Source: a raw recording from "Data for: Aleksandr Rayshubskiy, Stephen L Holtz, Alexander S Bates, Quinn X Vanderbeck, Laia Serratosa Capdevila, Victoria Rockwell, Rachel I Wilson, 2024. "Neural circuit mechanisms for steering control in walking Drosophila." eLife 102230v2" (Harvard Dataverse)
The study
The paper concerns neural circuits that control steering in walking flies. This deposit holds 177 two-photon trials of 60.5 s from four experimental and four control flies. File names suggest that puffs (presumably ATP) were meant to activate P-EN1 neurons through the channel P2X2 while E-PG compass neurons were imaged; controls apparently lack the P-EN1 driver.

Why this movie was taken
It is one trial of that collection, experimental fly 19, trial 12, not chosen for its content. The living fly is inferred to be tethered on a ball; walking is not shown. Top: green, inferred GCaMP6f in E-PG neurons (brighter when calcium rises); magenta, red detector, source unknown. Bottom: green dF/F of the same field, black-red-yellow-white for 0 to 2.9, relative to each pixel's 20th percentile. The central complex is imaged; the neuropil is not named (possibly the ellipsoid body seen obliquely). 250 frames, 0.242 s each, 0 to 60.5 s. Inferred puffs at 5.3, 15.7, 22.8, 36.4, 44.8 and 53.5 s; substance, dose and site unrecorded. Each frame averages 3 volumes of 16 planes, so depths overlap. Smoothed, not motion-corrected: brain movement can change dF/F. Scale and orientation unknown.

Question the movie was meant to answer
Does the pattern of green signal change over the trial, where, and does any change relate in time to the puffs?

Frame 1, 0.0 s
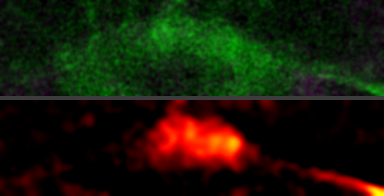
The E-PG compass neurons are holding a single localized patch of raised calcium, which probably encodes the fly's current sense of heading. In other work, E-PG neurons tile the ellipsoid body in wedges and send axons to the protocerebral bridge and gall. Local excitation and broad inhibition confine their activity to one bump. P-EN neurons receive E-PG input in the bridge and return it to the ellipsoid body shifted by about a wedge, so turning signals push the bump around the ring. Puffing ATP onto P2X2-bearing P-EN1 neurons should drive that shifting arm directly, testing whether the compass jumps and then holds its new position.

Here GCaMP6f outlines an arched neuropil, possibly the ellipsoid body seen obliquely. Its calcium is raised over the crown and the adjoining shoulder, strongest near the shoulder's outer edge, while both lower flanks stay near baseline. That is what a bump would look like, although overlapping depths prevent assigning it to particular wedges. A thin process leaving beside that shoulder is also bright; it may be an E-PG neurite bundle, but so narrow a structure could gain dF/F from slight brain movement. No puff has yet occurred, so this pattern is the circuit's own starting state.

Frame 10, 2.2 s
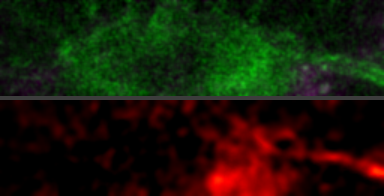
The E-PG population is relocating its activity patch without a puff, so the compass is moving on its own inputs. Calcium first concentrates at the crown, peaking near 0.7 s as the shoulder fades. By 1.5 s the crown is dimming; at 1.9 s a weak patch reappears on the shoulder, and by 2.2 s it has strengthened in the lower flank on that side, with the crown near baseline. The intermediate shoulder position favours a reversal and sweep along the arch over a simple jump, though the weak signal leaves this uncertain.

The fly probably turned one way and then the other, with P-EN neurons pushing the bump, but walking is not shown. The dimness in transit could reflect activity passing quickly through successive wedges, smeared by frame averaging.

The brain also moves: the neurite bundle and the outline of the opposite flank shift together between the first frames and 1.7 s. That shift is only a small fraction of the patch's displacement, and the outline is steady from 1.7 to 2.2 s while the patch moves, so movement alone poorly explains the relocation.

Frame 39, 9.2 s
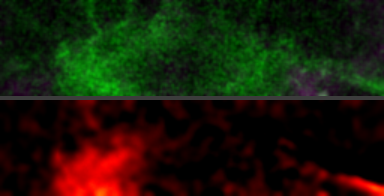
The E-PG bump enters the lower ring just after the first puff, leaving a flank where it had held weakly for about a second, and then swings between the two flanks. After 2.2 s the neurite-side flank fades, leaving little signal at 3.4 s. From 4.1 s until the puff at 5.3 s, weak E-PG calcium stays in the opposite flank. At 5.8 s, half a second after the puff, activity spreads along the lower margin, and by 6.8 s it is concentrated at the neurite-side base, at its strongest so far. It does not stay there: the opposite flank is active at 7.3 to 7.5 s, the neurite-side base again at 8.0 s, and the opposite flank once more by 9.2 s.

Passage along the lower margin suggests that the neuropil closes as a ring partly outside the field, so the dim moment at 3.4 s may be a bump out of view.

P-EN1 drive could have pulled the bump into the lower ring and strengthened it, but a comparable shift between flanks preceded the puff, so turning could explain the displacement. Brain movement is strong from 6.6 to 7.3 s and may inflate the 6.8 s peak; the opposite-flank patch persists at 7.5 s, when the brain is nearly back in place. If P-EN1 did shift the compass, the new position did not last.

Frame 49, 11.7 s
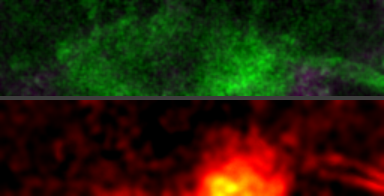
The E-PG bump reverses and crosses the neuropil with no puff nearby, so the compass circuit can make this journey on its own. E-PG calcium climbs from the flank opposite the neurite bundle to the crown by 9.7 s and peaks on that shoulder at 10.0 s. It then slides back down the flank by 10.9 s, spreads weakly along the lower margin of both flanks at 11.2 s, and is strong in the neurite-side flank at 11.7 s.

This repeats the route seen after the 5.3 s puff, weakening the case that P-EN1 activation caused that shift. The lower-margin stage supports a closed ring, though one patch fading as another rises would look similar. P-EN input during turning probably drives the travel. In other work bump strength grows with turning speed, which could explain the 10.0 s peak, as could several wedges overlapping in depth. Brain movement redraws the neurite bundle as paired streaks, but cannot readily explain such broad, alternating activity.

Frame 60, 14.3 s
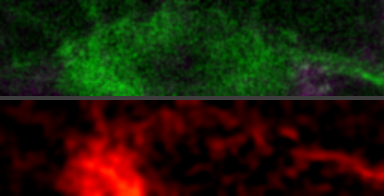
The E-PG bump moves back and forth and then changes flanks, all before the second puff and more than six seconds after the first, so the circuit's own inputs probably drive it. At 12.1 s E-PG calcium drops in the neurite-side flank and spreads weakly along the lower margin, then surges in the same flank at 12.6 s. The bump probably retreated toward or beyond the field's lower edge and returned; brief weakening is an alternative.

By 13.1 s activity covers the neurite-side shoulder and crown, where it lingers, weaker, until 13.8 s. At 14.1 s two patches coexist: the crown and neurite-side shoulder are fading while a new patch rises in the opposite flank, with the shoulder between them near baseline. By 14.3 s only the opposite flank remains active.

One patch fading as another rises looks more like a jump than a sweep over the crown. Broad inhibition would let the stronger patch win within a frame or two. A very fast sweep, averaged within one frame, or entry from the lower ring could look the same, so the route is unresolved.

Brain movement again alters the neurite bundle, but poorly explains whole-flank exchange.

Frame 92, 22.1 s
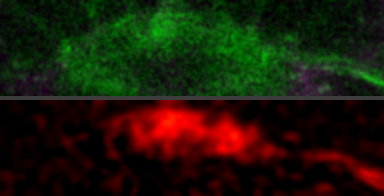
The E-PG bump reverses its travel just after the second puff and drops into the lower ring, as P-EN1 drive might produce. From 14.8 s it had been climbing the flank opposite the neurite bundle, and at 15.6 s, essentially at the 15.7 s puff, it spans that shoulder toward the crown. It dims at 16.0 s, and by 16.3 s E-PG calcium is concentrated at the lower margin on the same side of the midline, with a weaker extension toward the neurite side by 17.0 s.

Lower-ring activity also followed the first puff, but here it stays mainly on the side where the bump began. The unprompted trip after 10.0 s descended the same flank, so turning remains a rival explanation.

The bump then grows strong in that flank, saturating the dF/F scale from 18.5 to 19.2 s as it climbs slightly. It halves at 19.4 s, and by 19.7 s it has crossed to the neurite-side base, about four seconds after the puff. This crossing takes only about half a second, so the circuit can exchange flanks abruptly without immediate P-EN1 drive.

By 20.9 s activity is weak and diffuse over the neurite-side shoulder and crown, strengthening there by 22.1 s, before the third puff. The compass again fails to hold its post-puff position, probably because turning inputs keep updating it.

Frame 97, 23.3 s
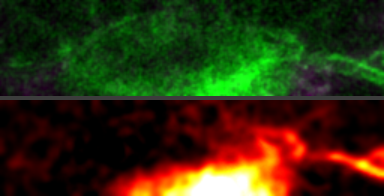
The E-PG bump moves quickly down the neurite-side flank and intensifies just after the third puff, the best fit so far to P-EN1 drive. E-PG calcium was already strengthening over the crown and neurite-side shoulder by 22.4 s, and at 22.8 s, essentially at the puff, its peak shifts to the shoulder. By 23.1 s activity fills the flank below; by 23.3 s it is centred at the flank's base and spreads along the lower margin, saturating the dF/F scale while the crown is near baseline.

This is the opposite rotation to that after the first two puffs, yet all three brought activity toward the lower ring. The puffs may excite a subset of P-EN1 columns that pulls the bump to one region, rather than turning it in a fixed direction, but the peaks differed and fast turning remains possible.

The neurite bundle doubles and a loop at the rim brightens as the lower ring lights up. The landmark seen by the red detector holds nearly still meanwhile, and raw E-PG fluorescence rises broadly. A real calcium increase, perhaps including E-PG neurites serving these wedges, is therefore likelier than brain movement, although a small change of depth cannot be excluded.

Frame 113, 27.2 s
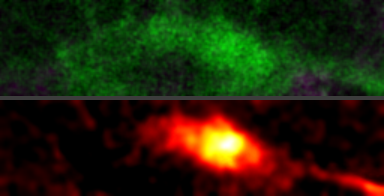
The E-PG bump spreads past the midline in the lower ring, then reverses and returns close to its position at the third puff, so the displacement was transient. From 23.6 to 24.3 s, about 0.8 to 1.5 s after the puff, E-PG calcium saturates the dF/F scale along the lower margin and reaches the opposite base, the strongest lower-ring activity so far. Its two peaks are perhaps the edges of a bump centred below the field. By 24.5 s it is concentrated again at the neurite-side base. It fills that flank strongly at 25.3 s and reaches the shoulder by 26.0 s, where travel slows; the flank below empties, the shoulder stays intense until 27.0 s, and an extension reaches the crown by 27.2 s.

A brief P-EN1 push followed by recovery would fit. In other work, flies make compensatory turns when a rotated visual scene displaces their heading from a goal (PMC10881397), and such a turn would carry the bump back here. Without walking data that remains a guess, and ordinary left-right turning would look the same. The brain is nearly still for most of the climb, so movement cannot readily explain its order.

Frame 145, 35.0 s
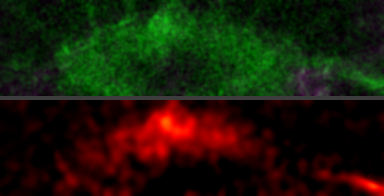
The E-PG bump wanders over the neurite-side half of the arch, then weakens and broadens over the crown, with no puff between 22.8 and 36.4 s. E-PG calcium edges from the shoulder to the crown by 28.7 s and is back on the shoulder by 29.9 s. It fills the flank to its base at 31.1 s and remains there, slightly weaker, to 32.3 s. It then climbs again and strengthens on the shoulder at 33.0 s. By 33.8 s weaker activity spans the crown and shoulder; by 35.0 s it peaks at the crown and extends down both sides.

The descent at 30.6 to 31.1 s follows the flank used after the third puff, but it is weaker and stops at the flank's base without spreading across the lower midline. P-EN1 drive is therefore not needed for travel along this flank, though it may account for the strength and for the spread through the lower ring after the puff. The late dimming could mean slower walking, because bump strength varies with turning speed in other work (PMC5440168), or activity smeared across wedges. The neurite bundle stays bright throughout, so it does not track bump position here.

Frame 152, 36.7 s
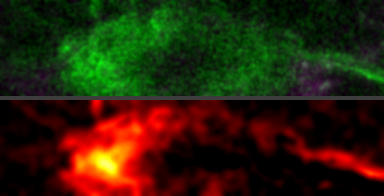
The E-PG bump is already travelling from the crown into the flank opposite the neurite bundle when the fourth puff arrives, so the circuit's own inputs, probably turning signals carried by P-EN neurons, must have started this move. E-PG calcium surges at the crown at 35.2 s, extends toward that shoulder by 35.5 s, and by 36.0 to 36.2 s is weaker but spread from the crown down to the flank's base. At 36.4 s, essentially at the puff, the flank and shoulder brighten, and by 36.7 s the peak is concentrated in the flank while a weaker tail still reaches the crown.

P-EN1 drive could have added this late strengthening, since excitation would sharpen a spread-out bump. However, the crown surge was as abrupt and nearly as strong without a puff, so strength alone does not identify a puff effect. Brain movement may also contribute, but cannot readily explain a shift confined to one side of the arch. Whether the bump continues toward the lower ring, as after earlier puffs, is not yet visible.

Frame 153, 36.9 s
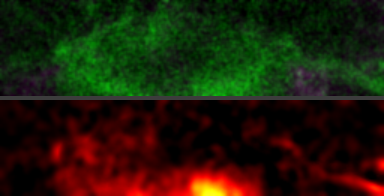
The E-PG bump reaches the lower ring within about half a second of the fourth puff, continuing the travel already under way and again fitting P-EN1 drive. In a single frame, E-PG calcium falls sharply throughout the flank opposite the neurite bundle and rises at the lower margin, peaking just to the neurite side of the midline, with a weaker band trailing back to the old flank. That band suggests a sweep around the ring, but an imposed jump would look similar at this frame rate.

Strong excitation at the new site could recruit broad inhibition that silences the old one, as in other work. All four puffs have now been followed by lower-ring activity, although an unprompted crossing after 10.9 s took a similar route, so a fast turn remains possible. The neurite bundle blurs and shifts, so brain movement may exaggerate the flank's abrupt loss; it less readily explains the simultaneous rise in raw fluorescence at the lower margin.

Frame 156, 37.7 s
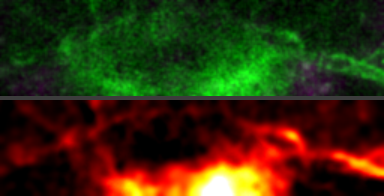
The E-PG bump stops advancing and grows stronger and broader in the lower ring, as sustained P-EN1 drive after the fourth puff might produce. E-PG calcium saturates the dF/F scale just to the neurite side of the midline by 37.2 s, and its peak stays there. A second, weaker peak appears at the base of the opposite flank by 37.4 s, and by 37.7 s activity extends up the lower neurite-side flank while the crown remains near baseline.

Strengthening without clear travel fits fast turning less well, although the bump's centre may be moving below the field. A similar two-peaked pattern followed the third puff by 1.3 s, the same delay as here, despite arrival from the opposite side. This supports a pull toward one region, probably through lingering ATP or recurrent excitation.

The shoulder rim and neurite bundle sharpen together, so brain movement probably inflates their dF/F, but raw fluorescence also rises broadly in the lower neuropil.

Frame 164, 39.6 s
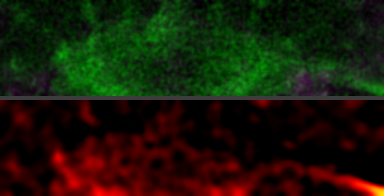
The E-PG bump resumes its advance, surges in the neurite-side flank 1.5 s after the fourth puff, then weakens, so the pause in the lower ring was brief. By 37.9 s E-PG calcium saturates the dF/F scale across the lower flank while the opposite base falls toward baseline, as expected if one peak wins through mutual inhibition. The flank is weaker by 38.4 s. The stronger side then switches to the opposite base at 38.6 s, back at 38.9 s, and across again by 39.1 s, leaving only weak activity at 39.6 s.

P-EN1 drive probably wanes as ATP clears, but slower walking or a bump centred below the field could also explain the dimming. The rapid exchanges may reflect competing weak peaks, or brain movement sampling different depths, which the changing neurite bundle makes plausible.

The third puff gave a similar neurite-side concentration at 1.7 s, but the bump then climbed strongly toward the shoulder. The shared early response supports a common pull; the divergence afterward suggests the circuit's own inputs regain control.

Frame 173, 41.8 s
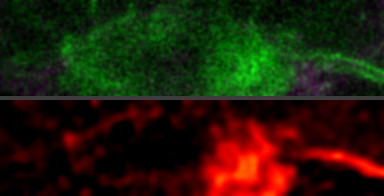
The E-PG bump regains strength and travels through the lower ring from one flank to the other, with no new puff since 36.4 s. E-PG calcium is weak and diffuse at 39.8 s, then concentrates strongly in the flank opposite the neurite bundle by 40.3 s. At 40.8 s the bases of both flanks are active; by 41.1 s the neurite-side base dominates, the opposite flank falls to baseline by 41.3 s, and activity climbs the neurite-side flank by 41.8 s.

Turning input through P-EN neurons probably drives this ordered travel, with recurrent excitation and broad inhibition restoring a single patch, although lingering ATP cannot be excluded. The two-base stage fits a bump centred below the field. Its appearance so long after a puff shows that the two-base pattern alone does not identify P-EN1 drive, but here it is less than half as strong as it was 1.3 s after the fourth puff. Sharpened rims and a split neurite bundle show brain movement, but raw fluorescence also shifts from flank to flank.

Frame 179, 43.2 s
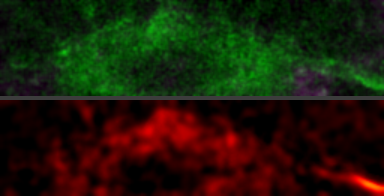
The E-PG bump peaks in the neurite-side flank, falters, partly recovers, then gives way to weak, broad activity over the crown, all without a puff since 36.4 s. E-PG calcium is strongest at 42.0 s and edges toward the shoulder by 42.3 s, continuing the climb. At 42.5 s it collapses within one frame to a diffuse trace with faint signal at both bases, then rebuilds in the same flank by 43.0 s. By 43.2 s the flank has dimmed and the crown is modestly active, with weak extensions down both sides.

The shift to the crown probably reflects turning input carrying the bump onward, with its low strength suggesting slow walking or passage through several wedges in one averaged frame. The brief collapse is less certain: the neurite bundle dims and splits at the same moment, so brain movement may explain much of it, although a real lapse in recurrent excitation is possible. For now the compass holds only a weak, poorly localized heading signal.

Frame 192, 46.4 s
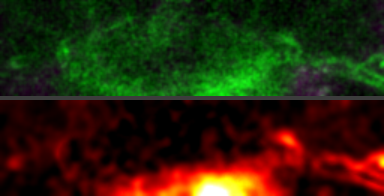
The fifth puff is followed by the clearest sign yet of P-EN1 drive: the E-PG bump leaves a flank where it had settled and grows intense in the lower ring. By 44.2 s E-PG calcium has re-formed in the flank opposite the neurite bundle, and at 44.7 s, just before the 44.8 s puff, it remains there, weaker. By 45.4 s that flank is near baseline and activity peaks at the lower margin, just to the neurite side of the midline. The peak saturates the dF/F scale by 45.9 s and stays there at 46.4 s, with a band extending toward the old flank.

The fourth puff drew activity to nearly the same place, supporting a pull toward P-EN1-favoured wedges, probably with broad inhibition silencing the old site. A fast turn remains possible. Rims and neurite bundle sharpen only after the shift, so brain movement may inflate the later peak but poorly explains the relocation.

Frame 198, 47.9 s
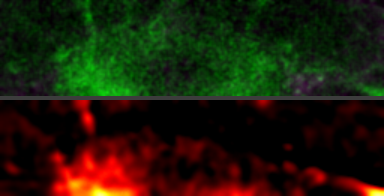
The E-PG bump swings into the neurite-side flank, then abruptly appears back on the side it occupied before the fifth puff, so this displacement also proves transient. At 46.7 s, E-PG calcium has peaks at both bases, the neurite-side one stronger. By 46.9 s, 2.1 s after the puff, that side wins and fills the lower flank, staying intense at 47.1 s. Within the next frame it collapses and the opposite base becomes active, remaining so through 47.9 s with a weak remnant across the lower margin.

Neurite-side surges also followed the third and fourth puffs, and the fourth was likewise followed by a switch to the opposite base, strengthening the case for a shared P-EN1 response. As that drive wanes, turning or other inputs may restore the earlier heading, by a true jump or a fast sweep below the field. Brain movement drops the neurite bundle at the switch, so depth sampling may exaggerate its abruptness, but raw fluorescence also changes sides and the new pattern persists.

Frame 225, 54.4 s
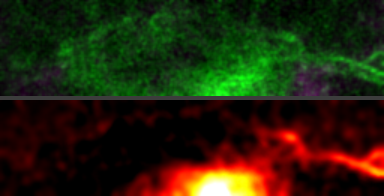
The sixth puff is followed by a well-isolated sign of P-EN1 drive: an E-PG bump that had kept mostly to one flank gives way to an intense one in the lower ring. After 47.9 s E-PG calcium strengthens in the flank opposite the neurite bundle, peaks at 48.4 to 48.6 s and fades by 50.1 s. Weak activity then shifts between the two bases, leading on the neurite side at 50.3 s, and re-forms in the opposite flank by 51.5 s. It dims again, then strengthens as it climbs toward that shoulder at 53.0 to 53.2 s. At the 53.5 s puff it weakens, and a faint patch appears at the neurite-side base.

That patch brightens nearly in place through 53.9 s while the old flank falls to baseline. By 54.4 s, 0.9 s after the puff, it saturates the dF/F scale just to the neurite side of the midline, close to the site favoured after the fourth and fifth puffs. Growth at one site as its rival fades fits local P-EN1 excitation with broad inhibition better than a visible sweep, though a fast turn provoked by the puff remains possible.

The brain shifts briefly at 53.7 to 53.9 s, but the red-detector landmark is back in place by 54.2 s while calcium keeps rising, so movement poorly explains the peak. The brightened rim and forked bundle may therefore be active E-PG neurites.

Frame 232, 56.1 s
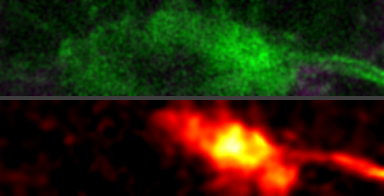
The E-PG bump holds in the lower ring and then climbs the neurite-side flank, as if released from a P-EN1 pull. E-PG calcium stays intense just to the neurite side of the midline until 54.9 s, 1.4 s after the sixth puff. By 55.4 s it fills the neurite-side flank, and by 55.9 to 56.1 s its peak is on the shoulder, with a weaker arm reaching the crown as the flank's base dims.

Pausing below and then entering this flank also followed the fourth and fifth puffs. Here, as after the third, the bump climbs on rather than switching sides, so what follows probably depends on turning input regaining control as ATP clears. It has not returned to its pre-puff flank.

The outline of the neuropil and the red-detector landmark hold nearly still throughout, which supports real travel through successive wedges. The forked neurite bundle and bright rim fade as the bump leaves the lower ring, perhaps because they belong to E-PG neurons of those wedges; a small change of depth is an alternative.

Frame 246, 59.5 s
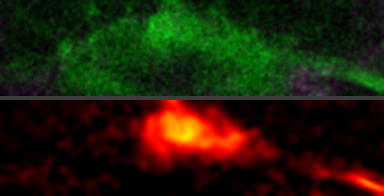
The E-PG bump finishes its climb and settles over the crown, so the compass holds a heading well away from the lower ring where the sixth puff drew it. E-PG calcium saturates the dF/F scale on the neurite-side shoulder at 56.6 s as the flank below empties. By 57.3 s the peak has reached the crown. Activity is shared between crown and inner shoulder at 57.8 s, then the crown leads from 58.3 s, weakening modestly by 59.5 s.

Fast travel followed by about two seconds of near-stability probably means turning input subsided while recurrent excitation and broad inhibition kept one patch alive. Six seconds after the puff, the bump has not returned to its pre-puff flank, so correction of an imposed error is not evident here, though a real turn could have set a new heading.

Raw fluorescence also brightens at the crown while the arch's outline holds roughly still, so brain movement poorly explains the shift.

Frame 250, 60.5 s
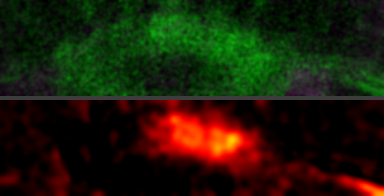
The E-PG bump edges back from the crown toward the inner neurite-side shoulder, so the compass ends the trial nearly, but not completely, stationary. E-PG calcium peaks on that shoulder at 59.8 s, strengthens by 60.0 s, holds at 60.3 s and weakens by 60.5 s, while the crown stays active throughout. A small turn could have shifted the balance between neighbouring wedges, with recurrent excitation keeping them in one patch. Rims sharpen at 60.0 to 60.3 s and blur as calcium drops, so brain movement may account for much of the strength change; the lasting shift in lead is harder to explain that way.

Seven seconds after the sixth puff, the bump remains far from both the lower ring and its pre-puff flank. Across the trial, lower-ring activity followed every puff. Its pattern in the first second or so was alike after five puffs, including the third, when the bump arrived from the other side; only the second stood apart. That fits transient P-EN1 drive toward one region. Unprompted journeys through the lower ring also occurred, at no more than about three fifths of the strength seen after the last four puffs, so walking data are still needed to separate P-EN1 drive from turning.

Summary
E-PG neurons hold one patch of raised calcium, the bump, which in other work encodes heading. P-EN neurons excite E-PG neurons and shift the bump as the fly turns, and inhibition helps keep it single (PMC5440168). Here the bump moved along an arched neuropil, probably part of the ellipsoid body ring. It began over the crown and neurite-side shoulder (0.0 s). Without a puff nearby it crossed between flanks along the lower margin (10.0 to 11.7 s), and it exchanged flanks within a frame or two (14.1 s; 19.4 to 19.7 s).

Lower-ring activity followed all six puffs, peaking 0.8 to 1.6 s later. It was modest after the first two and strongest after the third (23.6 to 24.1 s), when it spread across the midline. After the last three it peaked just to the neurite side of the midline (36.9, 45.4 to 46.4 and 54.4 s). The displacements were transient. The bump settled over the crown by 58.3 s and ended, at 60.5 s, close to its starting place.

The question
The movie largely answers this. The E-PG pattern changes continually among crown, shoulders, flanks and lower margin, with raw fluorescence moving too, and entry into the lower ring is related in time to the puffs. Lower-midline dF/F reached 2.0 to 2.7 after each of the last four puffs, against about 1.2 at most in unprompted journeys. Randomly placed puff times matched the observed mean response in about 0.1% of draws, or 2% when the real puff sequence was shifted in time. The pairs 44.7/45.4 s and 53.5/54.4 s show the change best. The brain was nearly still for the third response and at the peak of the sixth.

Other trials bear on the cause. In one trial each from experimental flies 17 and 23, the pattern after puffs was alike from puff to puff (mean correlation 0.98 and 0.83). In two trials of one driverless fly it was 0.04 and 0.19. This supports P-EN1 activation. It does not prove it: some puffs in one control trial were followed by flank activity, walking is not shown, and substance, dose and puff times are inferred.

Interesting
1. Patterns after puffs one and three to six were alike (correlations 0.80 to 0.94), although the bump lay opposite the neurite bundle before five puffs and on the neurite side before the third. Opposite rotations with a shared endpoint favour a pull toward certain wedges over a fixed shift. The second puff, which left activity on the other side of the midline, does not fit. Moderate confidence; puffing at many bump positions would test it.

2. After the first, fourth and fifth puffs, activity switched between the flank bases (6.8 to 9.2 s; 38.6 to 39.1 s; just after 47.1 s). Competing peaks could produce this, as could a bump passing below the field. A similar exchange at 19.4 to 19.7 s came four seconds after a puff. Moderate confidence in the exchange, low in its cause; faster, motion-corrected imaging of the whole ring would test it.

3. Bump strength varied without new puffs, peaking at 48.4 to 48.6 s, fading by 50.1 s, and saturating the dF/F scale at 18.5 to 19.2 s. Turning speed or arousal may set it. A rim loop beside the neurite bundle was bright only after the last four puffs and may belong to E-PG neurons of the favoured wedges. Low confidence; compare with ball rotation and a calcium-insensitive E-PG marker.

